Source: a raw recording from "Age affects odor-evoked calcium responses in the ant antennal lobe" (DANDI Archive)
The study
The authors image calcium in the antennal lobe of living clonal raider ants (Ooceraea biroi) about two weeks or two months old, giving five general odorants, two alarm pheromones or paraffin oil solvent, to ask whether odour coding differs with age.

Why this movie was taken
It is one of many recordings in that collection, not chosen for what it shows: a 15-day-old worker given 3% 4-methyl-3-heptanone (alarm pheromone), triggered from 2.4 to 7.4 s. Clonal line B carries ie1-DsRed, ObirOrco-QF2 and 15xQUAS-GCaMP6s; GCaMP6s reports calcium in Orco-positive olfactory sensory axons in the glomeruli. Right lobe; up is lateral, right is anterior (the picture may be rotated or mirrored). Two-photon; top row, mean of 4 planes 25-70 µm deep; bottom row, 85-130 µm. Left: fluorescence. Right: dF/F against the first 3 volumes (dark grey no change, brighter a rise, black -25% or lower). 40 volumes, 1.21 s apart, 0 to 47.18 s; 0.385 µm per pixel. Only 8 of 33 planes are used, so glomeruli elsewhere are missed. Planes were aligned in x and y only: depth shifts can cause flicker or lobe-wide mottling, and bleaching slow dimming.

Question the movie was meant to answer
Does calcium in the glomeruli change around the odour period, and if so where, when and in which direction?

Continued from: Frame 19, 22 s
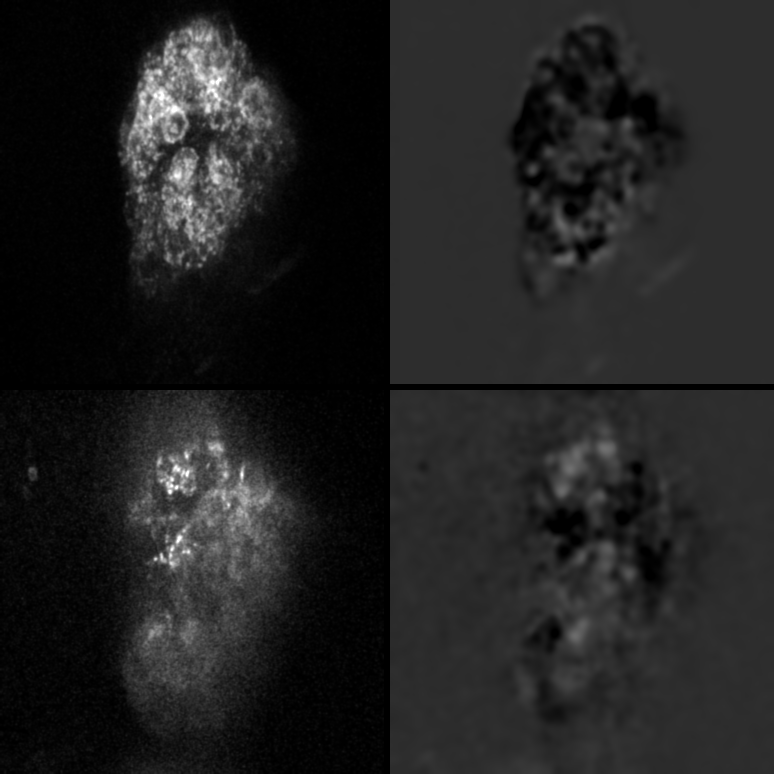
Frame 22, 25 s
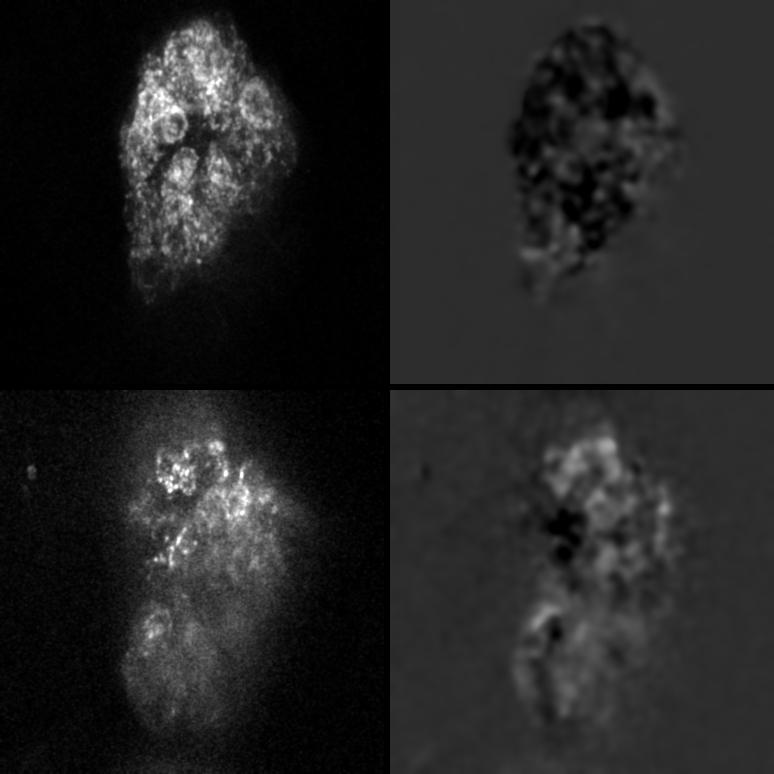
The lobe has probably jumped in depth again by 25 s, about 18 s after the pheromone trigger ended. Between 24 and 25 s the deep anterior terminals flip from dark to mostly above baseline, and the posterior-medial terminals regain a bright arc around a dark spot. The strongly dark shallow patch at the medial edge shrinks, and the strand beyond that edge is lost in the same volume, so different tissue has entered the planes. A deep ring toward the anterior side emerges earlier, at 24 s, and its rise may include calcium, but its outline sharpens as it brightens.

The deep lateral terminals dip at 24 s and are brighter again at 25 s, so the decay I suggested at 22 s was not sustained. Their puncta keep a similar layout, which leaves ongoing spontaneous calcium possible, but their dip and rebound also follow the movement. Nothing here supports a pheromone response.

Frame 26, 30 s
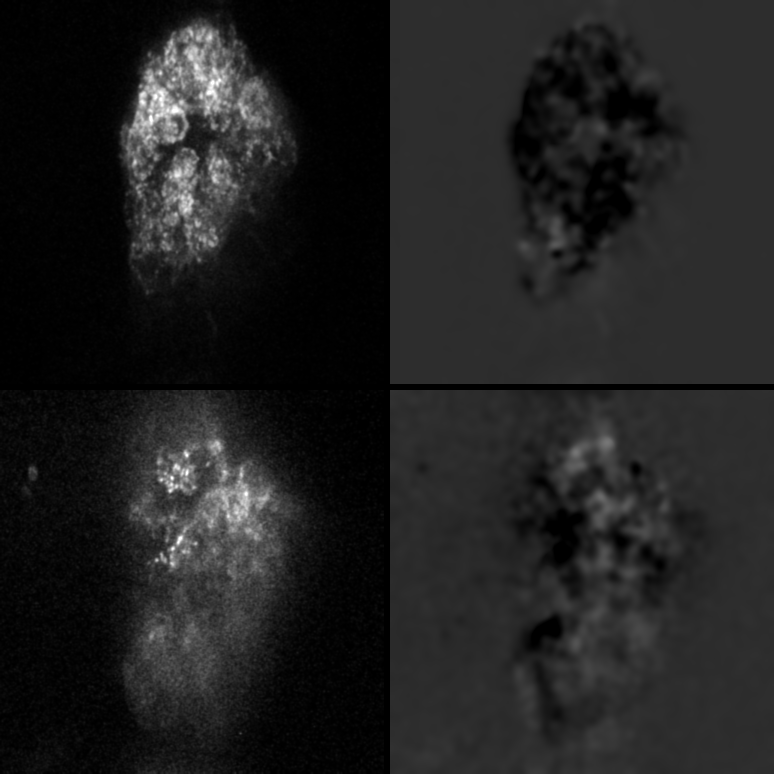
The lobe has probably kept rocking in depth, and about 23 s after the pheromone trigger ended its sensory terminals show no new odour-linked rise. The posterior-medial terminals lose their bright arc at 27 s, partly regain it at 28 and 29 s, then turn dark at 30 s. Both dim phases coincide with a faint strand appearing beyond the shallow medial edge, which again ties their GCaMP6s signal to which tissue lies in the planes.

The deep lateral terminals keep their rise through 27 s with only a slight dip, and are strongest at 28-29 s with their puncta in much the same layout. That makes spontaneous calcium somewhat more plausible there. However, they lose much of that rise at 30 s, as the deep anterior side also drops, so movement probably contributes. Shallow glomeruli stay mostly below baseline through these swings, which suggests a lasting shift in depth or tilt, perhaps with bleaching, more than odour-evoked inhibition.

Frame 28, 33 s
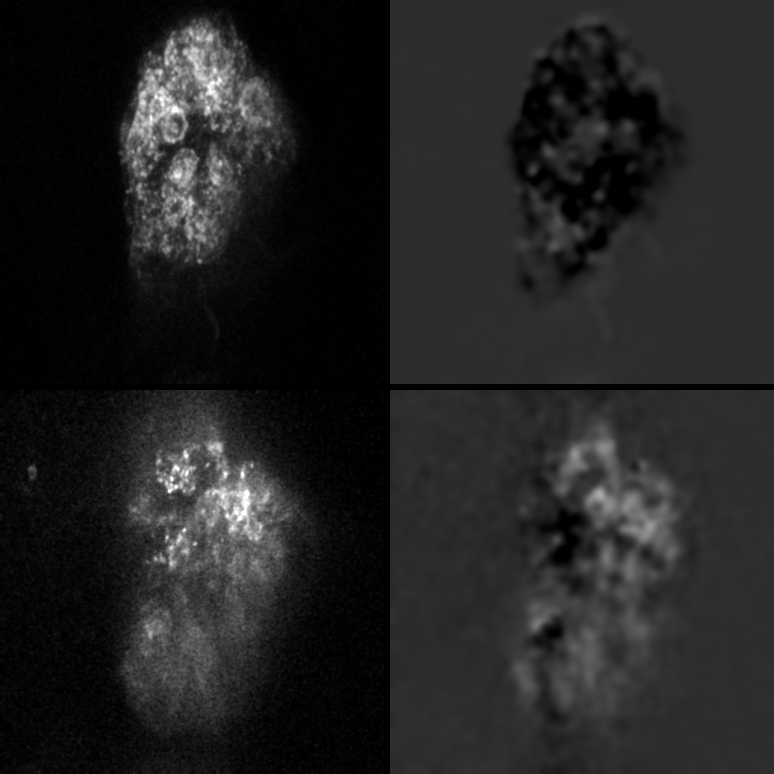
The lobe has probably shifted in depth again by 33 s, about 25 s after the pheromone trigger ended, and its sensory terminals show no odour-linked response. The deep anterior terminals stay mixed at 31 s, then rise together across several neighbouring glomeruli at 33 s. Bright puncta sharpen among them as the shallow anterior margin darkens, and a linear streak of puncta deeper in the lobe breaks into a looser cluster. Synchronous spontaneous input could add to the rise, but would not redraw that anatomy.

The posterior-medial terminals recover partly, with a small bright spot beside a shrinking dark patch. The strand beyond the medial edge is clear in this same volume, so my 30 s link between its appearance and their dimming was too simple; the lobe probably tilts as well as shifts.

The deep lateral terminals brighten at 31 s and ease slightly by 33 s, with their puncta little changed. Fluctuating spontaneous calcium therefore remains possible there.

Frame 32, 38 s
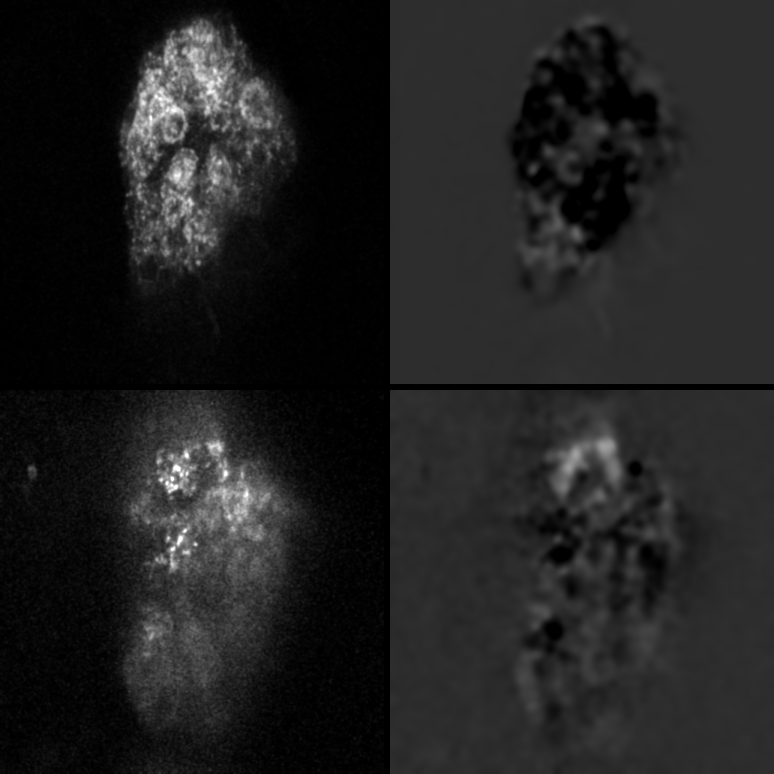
The lobe has probably rocked in depth and back, about 30 s after the pheromone trigger ended, and this now undercuts even the deep lateral terminals as a calcium candidate. Those terminals hold an arch-shaped rise at 34-35 s, fall to or below baseline at 36 s, then regain nearly the same arch by 38 s. The deep anterior terminals do the opposite: they dim at 34 s, partly recover, rise strongly at 36 s and turn patchily dark by 38 s.

Separate spontaneous events could alternate this way, but the anatomy changes too. At 36 s the ring-like glomerulus on the shallow anterior side blurs and the strand beyond the medial edge becomes clearer; both changes largely reverse by 38 s. I therefore gave the stable lateral puncta too much weight earlier as support for spontaneous calcium, since a slightly different slice through the same terminals could also explain their changing brightness. Shallow glomeruli remain mostly below baseline, and nothing here supports a pheromone response.

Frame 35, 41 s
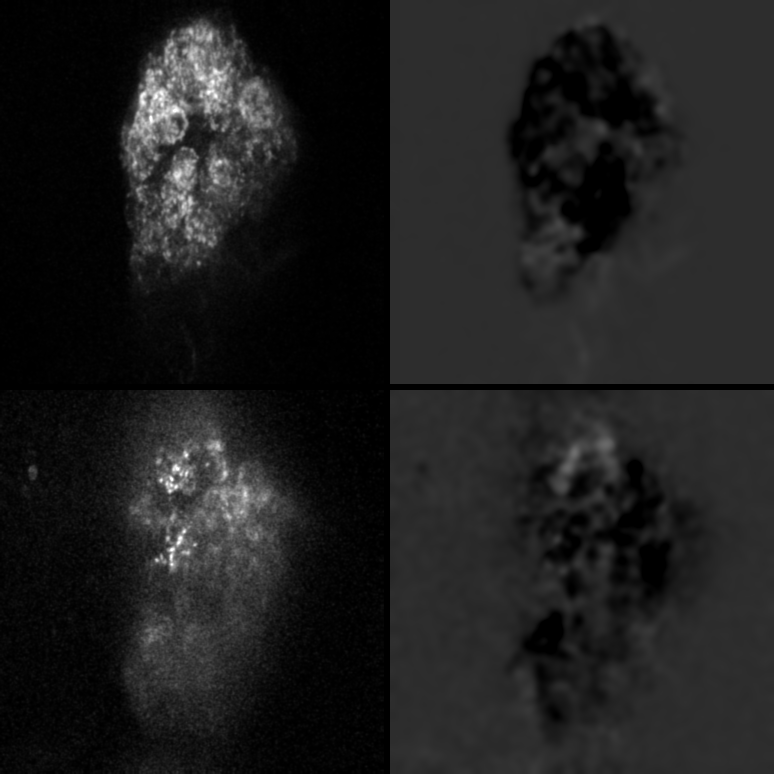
The lobe has probably rocked through two opposite depth shifts, and about 34 s after the pheromone trigger ended its sensory terminals show no odour-linked response. The deep anterior terminals flare at 40 s as bright puncta sharpen there, while the shallow posterior-medial tip and the strand beyond the medial edge fade. By 41 s both changes reverse: the anterior terminals turn strongly dark, the shallow tip and a curved strand return, and a faint fibre appears anterior-medially. A spontaneous burst of input could brighten the anterior terminals, but would not remove and restore the strand.

The deep lateral terminals hold their arch-shaped rise through 39 s, ease slightly at 40 s and weaken clearly at 41 s, with their puncta little changed. Decaying spontaneous calcium is possible, but the posterior-medial dark patch enlarges and most deep tissue dims in that same volume, so a common movement explains the drop better.

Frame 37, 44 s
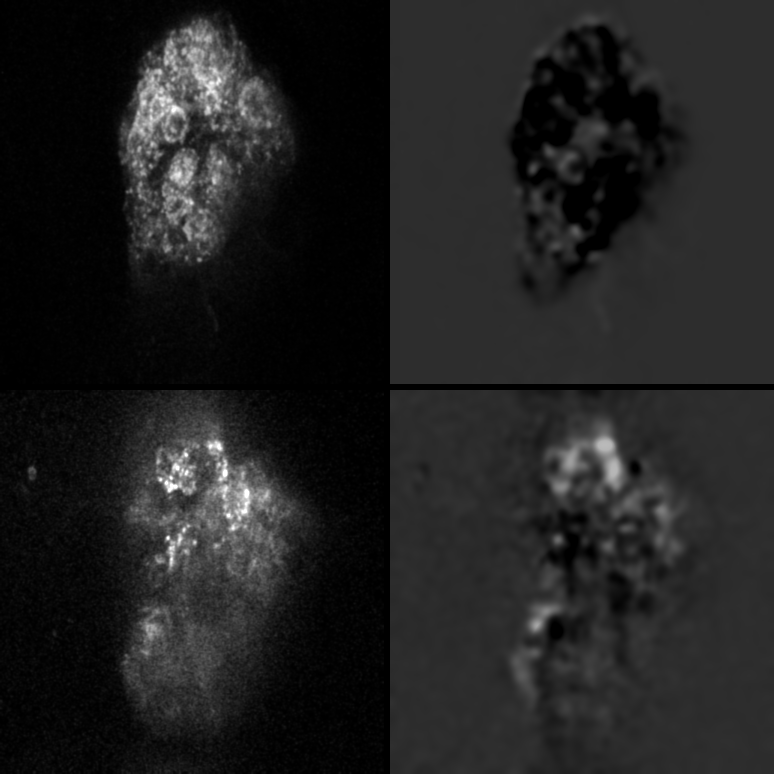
The lobe has probably jumped back toward its 40 s depth by 44 s, about 36 s after the pheromone trigger ended, with no odour-linked response in its sensory terminals. The deep anterior terminals stay dark at 42 s, then rise patchily within one volume as bright puncta appear among them. The posterior-medial terminals simultaneously regain a bright arc beside a shrunken dark spot. Spontaneous input could add to both rises, but the shallow posterior-medial tip fades, the strand beyond the medial edge changes shape and small shallow rings sharpen, so different tissue has entered the planes.

The deep lateral terminals recover earlier: their arch already strengthens at 42 s, before the anterior flip, and brightens further by 44 s. That timing slightly weakens my 41 s view that one common movement governs them, leaving spontaneous calcium possible. However, the arch also gains a small ring on its posterior side, so a changing slice or tilt could still explain it.

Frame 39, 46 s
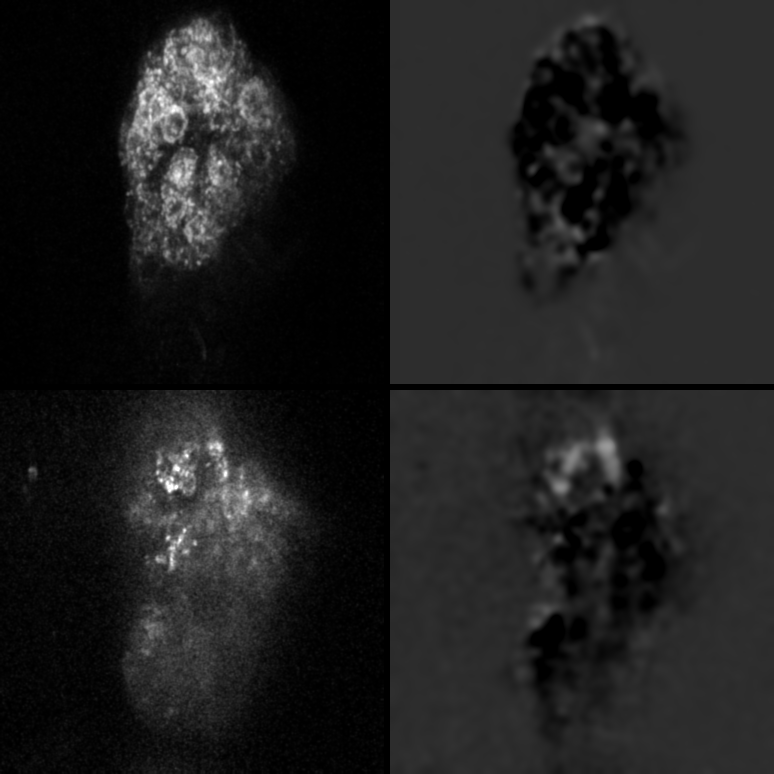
The lobe has probably drifted back toward its 42 s depth, about 39 s after the pheromone trigger ended, and its sensory terminals show no odour-linked rise this late. The deep anterior terminals turn from mostly raised to patchily dark by 45 s and strongly dark by 46 s, losing bright puncta. The posterior-medial arc fades over the same two volumes as its dark spot spreads. Calcium clearance could be this gradual, but the rounded shallow posterior-medial tip partly recovers and the fibre beyond the medial edge changes shape, so movement is likelier.

The deep lateral terminals dim only modestly and keep their arch and puncta while the rest of the deep lobe drops. Spontaneous calcium remains possible there, but that signal rises and falls without relation to the pulse. With the recording almost over, the posterior-edge terminals that stayed bright from 7 to 17 s remain the only plausible pheromone response in these planes, and movement could still hide other small ones.

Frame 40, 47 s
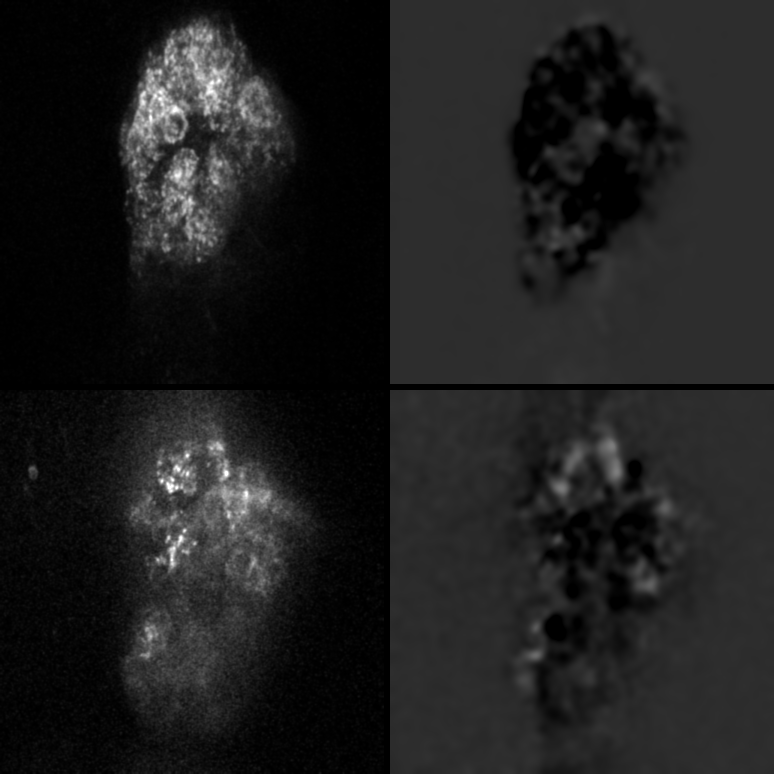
The lobe has probably shifted in depth once more in this last volume, about 40 s after the pheromone trigger ended, and its sensory terminals show no new odour-linked rise. A deep anterior glomerulus rises from strongly dark to above baseline, but its ring-shaped outline comes into view as it brightens. The posterior-medial terminals regain small raised spots beside a shrunken dark patch. Meanwhile the shallow medial rings blur and the fibre beyond the medial edge fades, so different tissue has entered the planes; a spontaneous burst could add to the anterior rise but would not do that.

The deep lateral terminals keep their arch and puncta but have dimmed in every volume since 44 s, so ongoing spontaneous calcium there may be fading, or the slice is changing. Their repeated rises, before the pulse and long after it, do not follow the odour. Shallow glomeruli end about 20% below their starting level after a steady decline, more likely from bleaching and lasting displacement than from odour-evoked inhibition. The only change here that fits the pheromone remains the posterior-edge rise from 7 to 17 s, which has not returned at that strength.

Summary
In the ant's antennal lobe, olfactory sensory axons expressing Orco converge on glomeruli; odour-evoked spikes let calcium into their terminals, and GCaMP6s brightens. From 0 to 2 s, before odour could act, the deep lateral terminals already changed from dim to bright, with anatomy changing alongside. During the pulse (2.4-7.4 s), anterior and posterior-medial glomeruli rose at 5 s, mostly fell at 6 s and partly returned at 7 s, as rings and a strand beyond the medial edge came and went. Within this movement, a small deep patch of terminals on the lobe's posterior edge jumped from below baseline at 6 s to roughly 70-90% above it at 7 s, stayed raised through 17 s with a peak of about 120-130%, and was near baseline by 18-22 s. Swings continued long afterwards elsewhere: the posterior-medial terminals were dark at 22 and 30 s, and the deep anterior terminals flared at 36 and 40 s and darkened at 41 and 46 s. Shallow glomeruli declined steadily to about 20% below the start. Movement in depth and tilt, with bleaching, explains most of this. The deep lateral terminals fluctuated but kept similar puncta, so spontaneous calcium there remains possible.

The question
The movie answers this only partly. Calcium probably rose in one small deep glomerulus on the posterior edge, from about 7 s, late in the pulse, to about 17 s. When the lobe's anatomy looked most alike before odour or after 18 s, that patch was only -9 to +14% from baseline, against +40 to +130% during the rise, so movement alone is an unlikely cause, although dips at 8 and 13 s show that movement changes its size. In a repeat trial of this pheromone in the same ant, the matching place also more than doubled at 7 s, though it rose again later; with propionic acid it rose by less than a third. Two other young workers given this pheromone showed a compact deep posterior rise of similar timing. I assign no other change to the odour: the shallow anterior margin was diffuse and weakened by 7 s, the larger posterior-medial arc reversed at 6 s as outlines changed, and the deep lateral rise began by 2 s and recurred through 47 s. No fall can be credited to odour-evoked inhibition. Other small responses, or ones in unsampled glomeruli, cannot be excluded, and no solvent trial was compared.

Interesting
1. The posterior-edge rise appears nearly 5 s after the trigger and outlasts it by about 10 s. Slow delivery and clearance of odour, or prolonged firing of these axons, could cause that. Confidence is moderate that calcium rose and low for the reason. Measuring odour at the antenna, with solvent trials and a calcium-insensitive marker in the same axons, would test this.

2. The deep lateral terminals repeatedly brighten and dim (for example 28-30 and 34-38 s) with little change in their puncta. Ongoing sensory firing could set a fluctuating baseline for this glomerular group. Confidence is low, because dips often accompany movement. Faster volumes and recordings with antennal input silenced would test this.

3. Several shallow glomeruli, including one beside the dark core, keep a bright rim and dim centre throughout. Sensory terminals may occupy the outer shell, leaving the centre to projection neurons or interneurons. Confidence is moderate for the pattern and low for its cause. Co-labelling those neurons with a synaptic marker would test it.

4. The lobe seems to move irregularly, without obvious locking to the pulse. Muscle contraction or haemolymph pumping could drive this. Confidence is moderate for movement and low for its source. Filming mouthparts, antennae and abdomen alongside imaging, with solvent trials, would show whether movement follows behaviour or odour.

